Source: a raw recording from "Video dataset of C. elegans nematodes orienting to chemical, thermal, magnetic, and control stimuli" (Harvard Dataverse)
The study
The authors film groups of wild-type adult worms in chemical, thermal or magnetic gradients and in matching controls, and track animal centroids to compare behavioural strategies between conditions.

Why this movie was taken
It is one of several repeats of the chemical condition, the raw version without track overlays. Nominally 20-30 day-1 N2 adults were placed in a droplet at the centre of a 10 cm square of agar; they can crawl away only once it is absorbed, at an unrecorded time. Diacetyl (0.1%), an attractant, was painted along one plate edge, out of view, 25 min earlier; its direction in the image is unknown. There is no fluorescent marker: worms are small bright curves in a single greyscale view of about the central 36 mm (roughly 56 µm/pixel, inferred). There are 360 frames, 5 s apart, about 30 min (inferred; no timestamps). Undulations are not resolved, and clumped worms merge. Background subtraction dims the static background and worms that stay put nearly throughout, and leaves dark halos around clumps. Fixed dark crosses, dots or scratches are taken to be plate features, reflections or pen marks.

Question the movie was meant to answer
How do the worms' positions change over time in a chemical gradient, and do their movements show any directional preference?

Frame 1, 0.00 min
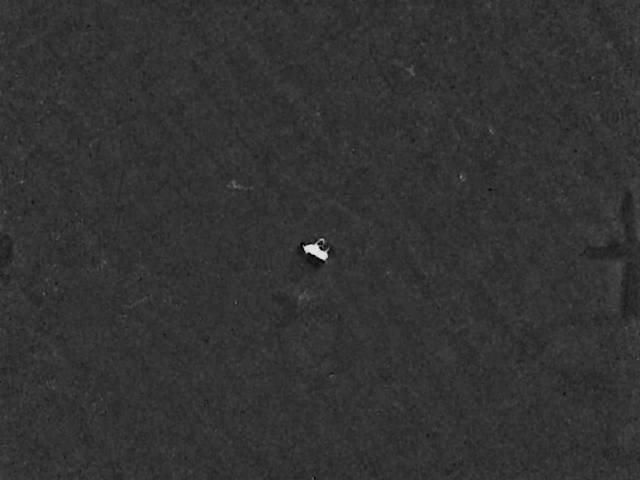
The actors are a group of young adult *C. elegans*, nominally 20-30, each about 1 mm long and crawling by body waves too fine to resolve here. From other work, diacetyl binds the receptor ODR-10 on the cilia of the paired AWA neurons. Because AWA responds mainly to changes in concentration, a moving worm compares odour over time. Downstream interneurons then suppress reversals and sharp turns when odour rises, permit them when it falls, and also bias gentle steering up the gradient. The experiment asks whether these individual decisions add up to a directional drift of the group, though the odour's direction in this view is unknown.

At this moment the worms are still gathered at the release site. They form one merged mass roughly 1.5 mm across, with no clear worm elsewhere on the agar, so the animals cannot be counted. Capillary forces from the remaining liquid probably hold them together, although the droplet's edge is not visible. One slender body arches out of the clump and a shorter piece projects beside it, so at least one worm has part of its body free of the mass. A single frame cannot show whether it is leaving, and a projection on one side is not yet evidence of preference.

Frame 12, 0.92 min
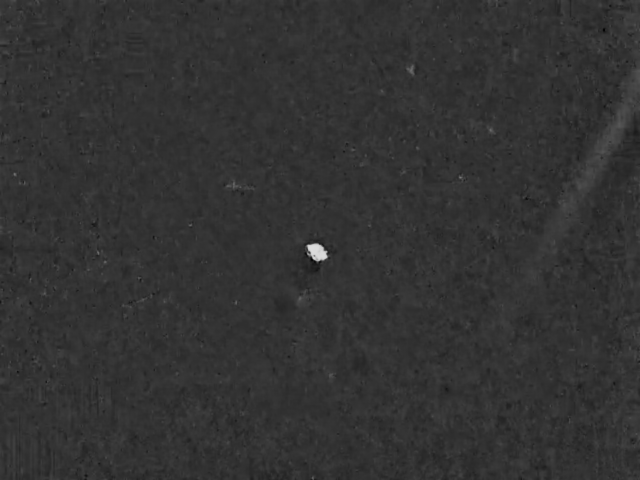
The worms are still held at the release site and none has left, so chemotaxis cannot yet show in their positions. The looped body opened into a hook within 5 s, shortened to a stub, and was gone by about 20 s, while the short piece beside it vanished even sooner, so those worms rejoined the mass rather than crawling away. Pulling by liquid, a reversal or simple bending could each explain this.

The mass is now more compact and rounded, a little over 1 mm across, but its outline keeps changing. Thin body parts have poked out and been lost on different sides, one of them about 0.4 mm long just 5 s ago. The animals are therefore active, probably bending against one another while surface tension in the remaining liquid draws them together. The droplet's edge is still not visible, so this remains a guess.

AWA may already be sensing diacetyl, but worms that cannot travel sample little of the gradient. The mass has barely shifted, and no direction is favoured. The broad streak at the side is far too large to be a worm.

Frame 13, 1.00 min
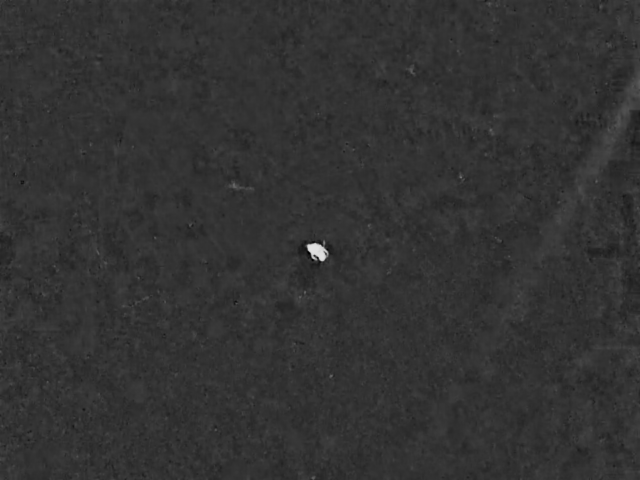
The worms at the edge of the clump are bending out from it, but the group remains held at the release site. Within 5 s, one side has opened into a slender loop, a curved body has separated from the mass along the opposite lower edge, and a thin, faint tip about 0.3 mm long pokes out nearby. These parts are shorter than a whole adult, so they are probably heads, tails or mid-bodies of worms still partly inside.

Adults crawling freely on agar typically cover around 1 mm in 5 s, yet none has cleared the mass, whose centre has barely moved. That fits restraint by remaining liquid or tangling better than idleness. Social clumping is less likely, because N2 carries the NPR-1 variant that makes worms largely solitary. Bodies project on several sides, so this looks like undirected struggling rather than a response to diacetyl.

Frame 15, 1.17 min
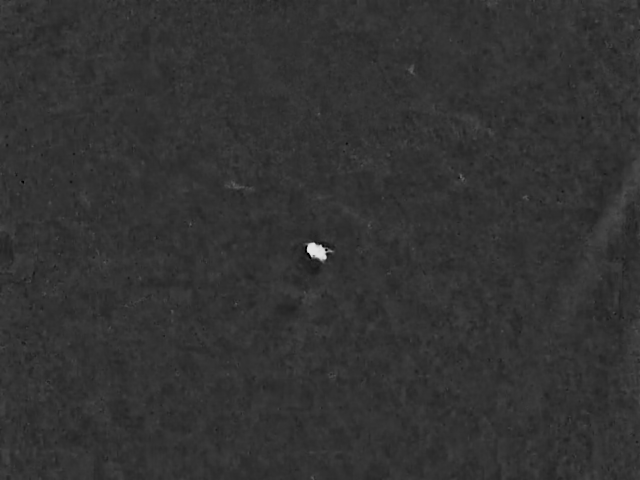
The worms are still extending parts of their bodies from the clump and losing that ground within seconds. The side loop and the separated lower body had closed back into the mass 5 s later. By now a thin body part reaches about 0.4-0.5 mm beyond a different stretch of the edge, with a small gap at its base where one worm bends or two bodies meet. A fainter tip shows on the opposite side. Each projection is under half an adult's length, so no worm is free.

In other work, body bends repeat about every 2 s in crawling and several times faster in swimming, so each 5 s step may skip whole bends and the projections need not be the same animals. Body-wall muscles are probably driving these bends, while a water film, whose surface tension far exceeds a worm's weight, pulls the bodies back. Tangling or reversals could do the same. The clump has not travelled, so there is still no directional preference to assess.

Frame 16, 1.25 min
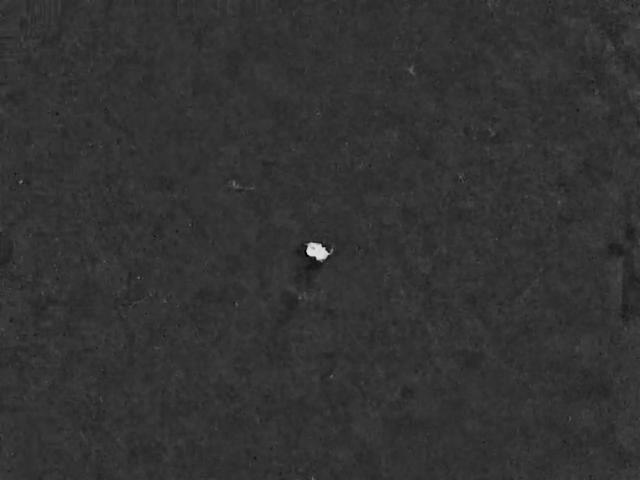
A worm at the clump's edge has probably kept part of its body outside while changing its bend, but no animal is free. The thin projection seen 5 s ago has become a slender hook about 0.5 mm long that curves back along the same side, and the gap at its base has closed. The faint tip opposite also remains, so this time the exposed parts were not both lost within one step, although different worms could have replaced them.

Worms lie on their side, so bends in the plane of the agar are dorsoventral. In other work, cholinergic motor neurons contract muscle on one side while GABA neurons relax the other, and that probably shapes this hook. A head sweep, a tail bend or pulling by liquid all remain possible. The exposed part curves without reaching farther out, and the mass stays put, which still favours restraint over departure or odour-guided movement.

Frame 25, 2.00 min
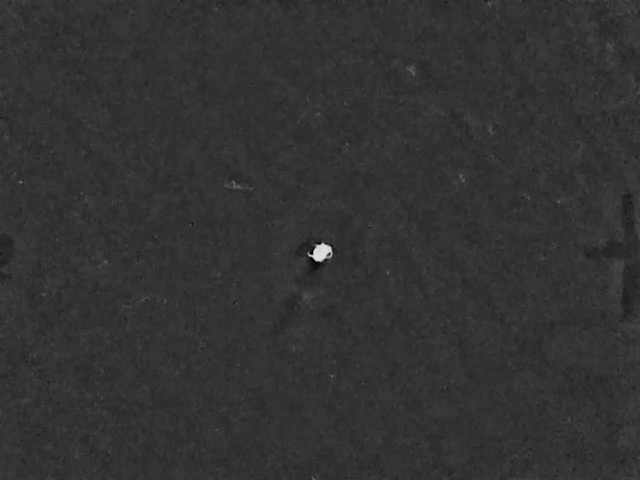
The worms remain trapped at the release site, still bending hard, and none has left after 45 s in which one crawling freely could have covered several millimetres. The earlier hook was gone within 5 s. Body parts then bristled from several sides and mostly drew back. The mass has become rounder but not smaller: it is slightly shorter and slightly wider than 45 s ago, about 1.1 mm across on average. That fits worms repacking against one another, and gives no sign of a shrinking water film.

One difference is that a bent body part on the side opposite the old hook has probably stayed exposed for about 15 s, longer than earlier projections. Across the clump, another worm bows outward and encloses a small gap. Such arches suggest bodies bending while held at both ends, by liquid or neighbours.

The clump's centre has crept roughly 0.2 mm, but reshaping or uneven pushing by many worms could cause that, so it is not evidence of attraction to diacetyl.

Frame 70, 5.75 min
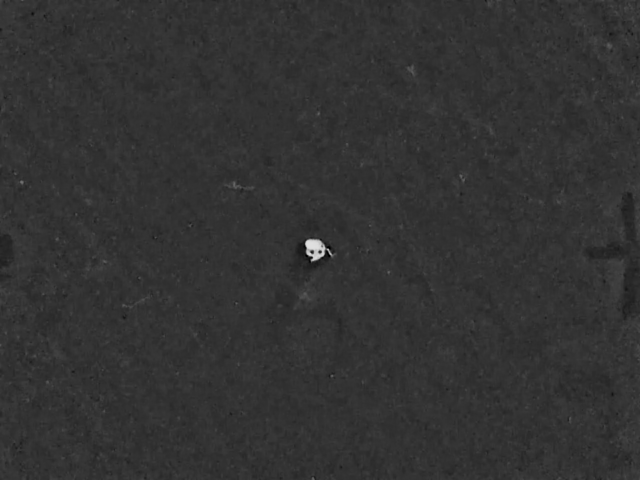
The worms are still confined at the release site nearly six minutes in, but they are repeatedly rearranging. The clump loosened into bent limbs and a side loop near 3.8 min, was compact with one thin projection near 5.2 min, and is now open again. Two rounded gaps about 0.2 mm wide lie between bodies, probably where worms arch around one another. The outline now covers about 1.0 mm², up from about 0.7 mm² at the start, so the worms are spreading from a pile rather than being squeezed by a steadily shrinking film, though liquid may still hold them together.

One worm now extends about 0.6 mm beyond the edge, among the longest reaches so far and over half an adult's length. Its junction with the clump is narrow, so it may be close to pulling free, but it has not left.

Projections have appeared on different sides, and the clump's centre has shifted only about 0.3 mm, within what reshaping could cause. AWA may be detecting diacetyl, but confined worms cannot turn that into travel, so no preference can yet be read.

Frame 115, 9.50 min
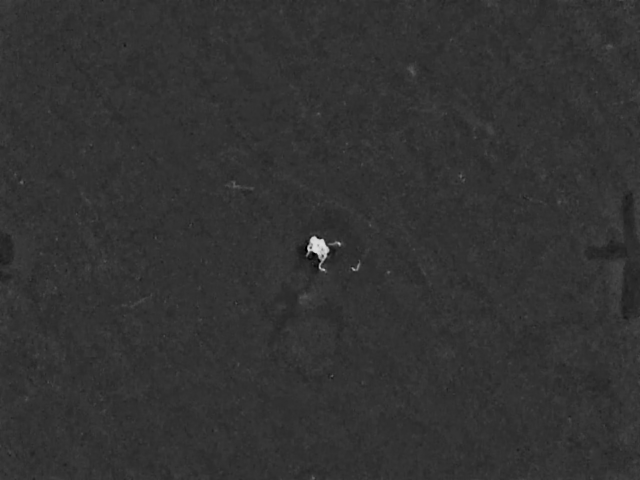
The worms' confinement is breaking down: at least one has separated from the clump, confirming that the projecting animal was on the point of escape. A whole worm lay clear of the mass by 5.83 min, only 5 s after it was seen joined by a narrow base. It moved to nearly 2 mm out, curled, briefly touched the clump's extended bodies again near 6.2 min and was free once more at 6.3. Near 7.7 min, perhaps two or three worms strung out from the clump in that direction. Now one hooked adult lies about 2.4 mm from the clump's centre, while others extend most of their bodies but stay attached.

The remaining liquid is probably draining or evaporating, so capillary pull weakens and body bends gain traction on agar. Yet the outliers have stayed within about 2.5 mm for more than three minutes, whereas free crawling could cross the view. Thin liquid may still hold them, or reversals and turns, including the local search worms make after leaving food, may keep them near. Some rejoined, as only one remains clearly separate.

Most of the separated worms, including the lasting outlier, emerged on one side, but others came away briefly elsewhere around the clump near 7.3 and 7.6 min. An easier exit or worms following one another could explain the bias as well as diacetyl, so it is not evidence of preference.

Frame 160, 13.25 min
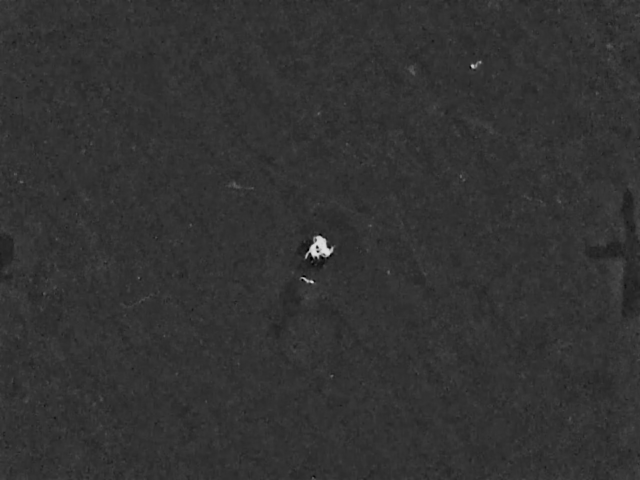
The first clear long-range departure has now occurred: one worm is crawling freely while most of the group stays clumped. Three worms lay separate from the mass by 11.3 min. One went out to nearly 4 mm, swung sharply onto a new course near 11.6 min, and then ran to over 8 mm by 12.3 min. It dawdled between about 8.3 and 9 mm for some 25 s, then ran again and is about 13.5 mm out now. Its two runs averaged roughly 0.17-0.19 mm/s, a normal crawling pace on agar, so its body waves now have full traction. Its compact, bent shape could mean it is turning.

Release remains piecemeal. Other bodies have extended or separated on several sides, and some evidently rejoined, since only one other clearly detached worm lies nearby, about 2 mm out. This further weakens any one-sided pattern and suggests that liquid or tangling still restrains the rest.

Straight runs broken by a slow spell and sharp turns are the pattern that AWA shapes when it suppresses turning as diacetyl rises, but ordinary dispersal would look the same. One worm's path cannot establish a group preference.

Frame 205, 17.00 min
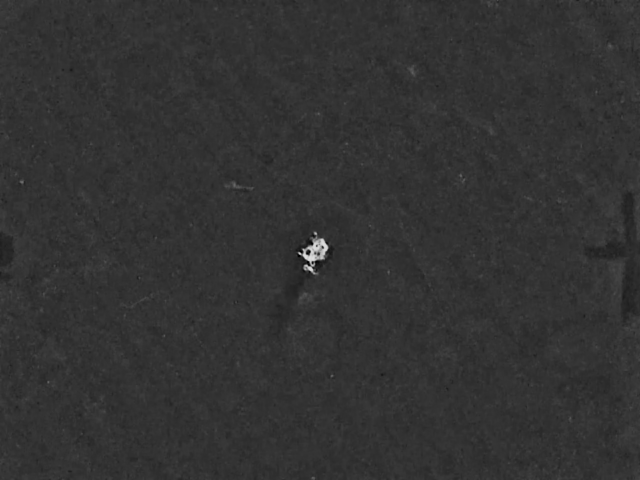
The worms are still in cycles of partial escape and return, while the one free crawler is no longer in view. That worm covered about 6 mm in 35 s on a course roughly 90° from its outward one, crawling at about 0.19 mm/s, which supports the earlier suspicion of a turn. It then swung outward to the nearby border, turned sharply once more, and was last seen less than 1 mm from that border at 14.3 min, so it almost certainly crossed. The turns could be responses to odour or spontaneous reorientation.

At the release site, two worms lay detached on different sides at 14.5 min, but all had rejoined by 14.75. A long arm and two bodies came out near 15.1 min, and the core was compact again by 15.25 with only a couple of bodies beside it. It then opened until about five bodies lay separate on opposite sides at 16.3 min. By 17.0 min most had rejoined, since at crawling speed they could not have left the view in 40 s. Residual liquid that lets worms slide around but holds them at its edge could explain this, as could reversals and local search. Releases on opposite sides further weaken any directional reading.

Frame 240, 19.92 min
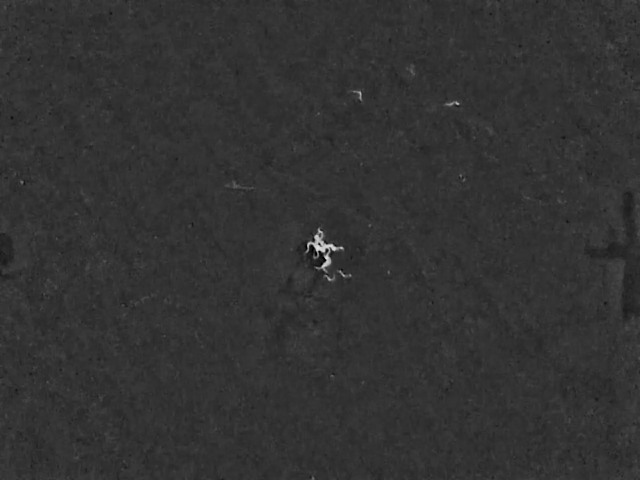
The worms are now being released faster: two more animals have escaped to free crawling, and the group left behind is looser. After several bodies separated on different sides near 18.5 min, one worm lay about 3 mm out at 18.9. A second left along nearly the same line about 15 s behind it. The two were roughly 5 and 7 mm out at 19.4, and are now about 9 and 11 mm away. If neither swapped places, they crawled at about 0.15-0.18 mm/s, so their muscle waves have full traction. They shared a route for the first 4 mm or so, which one easy exit or following could explain, and only then fanned apart, which suggests independent steering from there on.

The remaining worms still separate and rejoin. They drew into an open ring at 19.4 min, then spread into long limbs, with two S-shaped adults now detached nearly 2 mm out on the side opposite the departures. Less residual liquid probably lets whole bodies slide free.

Two departures into roughly the same sector would fit reversals being suppressed as diacetyl rises, but chance or an easier exit remains possible with so few animals.

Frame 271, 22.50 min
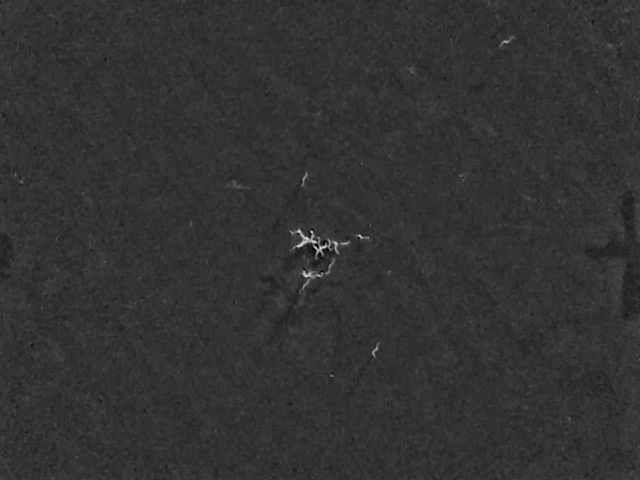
The worms' release is accelerating, and the clump is breaking up rather than only loosening. Its compact core at 20.3 min, which had reabsorbed the two S-shaped adults, is now a thin chain of crossed bodies plus a separate smaller group about 2 mm away. Residual liquid has probably thinned or broken into patches, though worms may still be tangled.

New animals are leaving on opposite sides. One is nearly 7 mm out on the side away from the earlier departures, covering about 3 mm in the last 25 s; another is nearly 4 mm out on the earlier side. This weakens the earlier hint of a favoured sector.

Of the two earlier escapees, one continued outward and probably crossed the border after 21.2 min. The other slowed, then turned sharply and crawled across the view at about 0.15 mm/s. That resembles a pirouette, the reversal-and-turn bout that falling odour promotes in other work, but spontaneous turning is equally possible.

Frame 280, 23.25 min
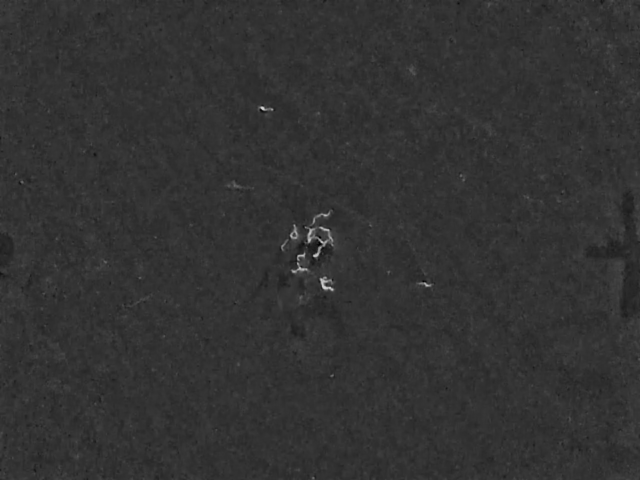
The free worms are now steering actively, and their courses disagree. The animal that was nearly 7 mm out did not keep going: it headed back to about 4 mm from the release site by 23.0 min, then turned roughly 90° and crawled outward again at about 0.18 mm/s. The worm near 4 mm on the other side reached about 8 mm, but it too turned roughly 90°. The two now head in nearly opposite directions, which argues against a shared heading. The earlier escapee crossed the border after 22.84 min. Falling odour could have released such turns: in other work AWA activity suppresses turning until it wanes, while AWC-ON responds to diacetyl removal and promotes immediate turns (PMC6054637). Local search would look much the same.

The group left behind is less connected, with several bodies separated by bare agar, probably because little liquid still joins them. One worm seems to close on itself in a ring, possibly an omega turn, the tight bend that reorients a crawling worm. Yet none has newly moved beyond about 3 mm, and a detached outlier rejoined within 10 s, so the acceleration I described has paused.

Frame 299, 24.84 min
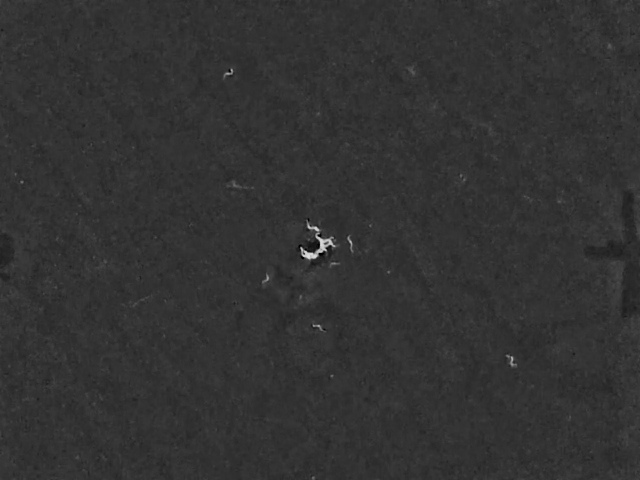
The worms left at the release site have partly regathered, while the two distant animals keep reorienting. Near 23.8 min many bodies lay apart with bare agar between them, but by now most have drawn into a thick, merged crescent. So the break-up I described at 22.5 min was reversible. Worms may be following the rim of a residual water patch, or repeatedly turning back; the dark centre may be only a subtraction halo.

One distant worm turned back, looped through 6-7 mm out, then resumed nearly its earlier outward course at about 0.15 mm/s, reaching nearly 13 mm. The other hesitated at 8.5-9 mm near 23.6 min, went on to about 13.5 mm, then turned sharply near 24.4 min and is now about 11 mm away. Bouts of turning between straighter runs fit AWA-guided correction, but equally spontaneous reorientation.

Escape has resumed modestly: another worm is a little over 4 mm out and one is about 3 mm out. These four outliers occupy different sectors, so no shared preference shows.

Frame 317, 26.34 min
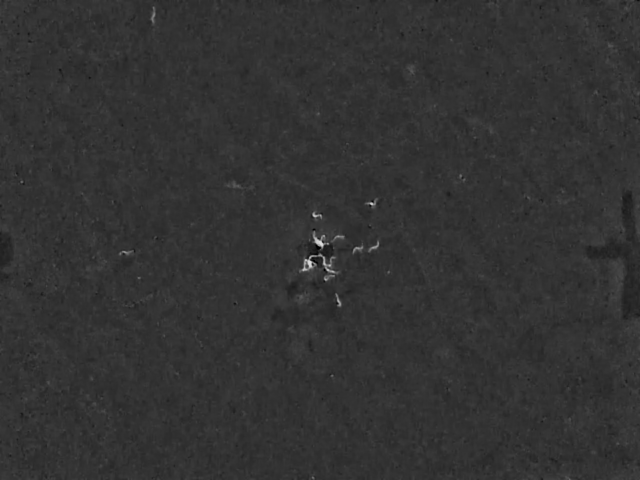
The worms are now coming apart mainly by their own crawling, as liquid probably no longer joins most of them. The merged crescent opened, regathered around 26.1 min and is now split into several groups, with about seven separate bodies within 4 mm, many in the S-shaped posture of crawling.

One worm that had been more than 4 mm out apparently crawled back to the group by about 25.8 min. Liquid could not pull from that distance, so turning back also keeps animals near; local search is a likely cause. In other work, AWC drives this high-turning state after food is removed.

The worm formerly about 3 mm out hesitated, then ran to about 11 mm at roughly 0.15 mm/s, consistent with suppressed turning. One far worm reversed course briefly, resumed and probably crossed the border. The other left view near 25.5 min; probably the same animal reappeared about 3 mm farther along that edge half a minute later.

Outward courses still diverge, and dispersal explains them as well as diacetyl attraction.

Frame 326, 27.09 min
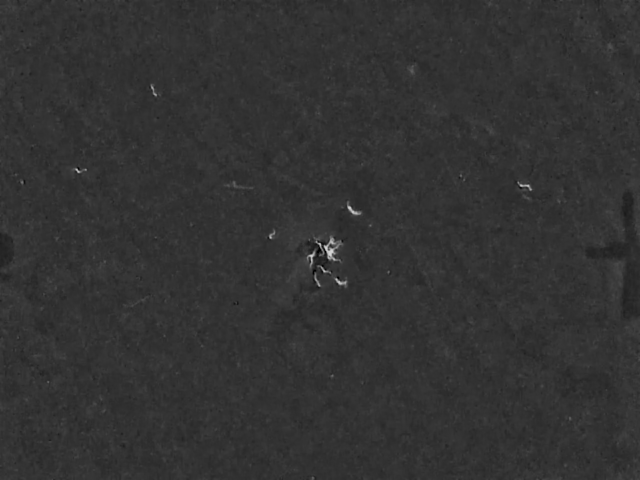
The free worms are mixing long runs with turns. One animal has crawled from about 3 mm to about 12 mm out, averaging roughly 0.2 mm/s, so reversals were probably suppressed. By contrast, one far worm turned roughly 90°, reached nearly 15 mm, then turned back inward in the last 5 s. Another travelled about 4 mm inward from near the border and then paused for about 15 s. Falling odour could trigger such reorientation, but spontaneous turns would look similar.

Nearer in, a worm that had lingered about 4 mm out for most of a minute was tightly curled for at least 5 s before moving off, as in an omega turn. It and a neighbour then converged about 3 mm out and probably now lie side by side as one thick body; chance contact and a shared liquid film could explain this better than social attraction.

The remaining group partly regathered, and a worm about 3 mm out crawled back, supporting active return. The outliers now all lie within one half of the view, but their headings conflict, so this is only a weak positional hint.

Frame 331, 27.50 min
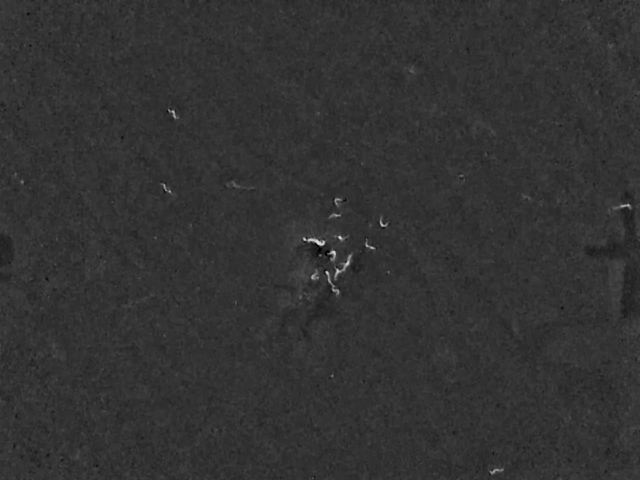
The worms at the release site are dispersing on their own power: the merged group has come apart into about ten separate bodies or small groups within about 4 mm, among the loosest states so far. Liquid probably no longer joins most of them, though earlier break-ups reversed. The thick body split into two worms within 10 s, confirming a side-by-side pair and suggesting chance contact; one then curled into a U, possibly beginning a turn.

Farther out, one worm held an almost straight run for 25 s at about 0.22 mm/s, reaching about 17 mm, so reversals were probably suppressed. On the opposite side, two distant worms crawled inward, one almost 5 mm, the other more slowly after pausing. These three now share a rough heading, as rising diacetyl could produce.

However, a worm entering across another border, probably a returning escapee, is crawling roughly the opposite way. Its arrival also removes the earlier one-half positional hint, and with so few animals coincidence remains likely.

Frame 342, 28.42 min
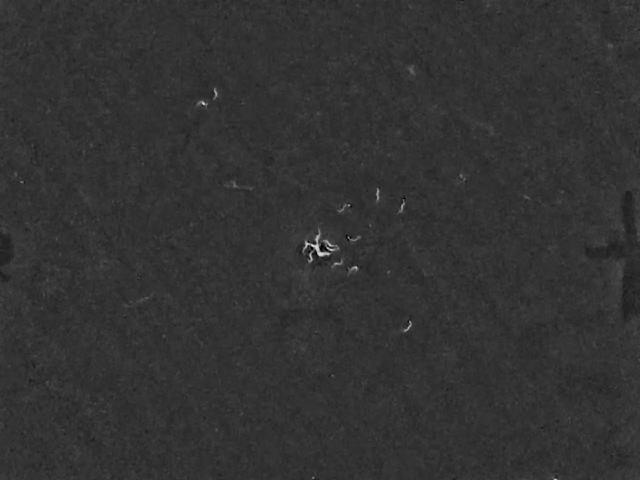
The worms at the release site are still cycling between dispersal and regathering. Their loose scatter thickened into a branched knot about 2 mm across, with bodies radiating from its middle, so the latest break-up also reversed. Worms probably crawl back through local search and are then held by a residual film or tangling.

Release continues at the edges: one worm ran from about 4 to 6.5 mm out at roughly 0.1 mm/s, and two others lie about 5 mm out. All seven or so separate worms near the knot occupy one side, a stronger positional hint than before, but an easier exit could produce it.

The shared heading of the three distant worms did not last. The straight runner was out of view by 27.67 min, and the worm that had come in across the other border dithered beside it and was gone again by about 28.2. Another turned off its inward course, curled into a near-closed ring, probably an omega turn, and then ran about 6.5 mm at 0.19 mm/s, roughly opposite to its last leg and well past where that leg began. It now lies within 1 mm of the third, slower worm, probably by chance. Falling odour, which in other work activates AWC-ON and promotes turns as AWA quietens (PMC6054637), could have triggered the omega turn, but spontaneous turning fits too.

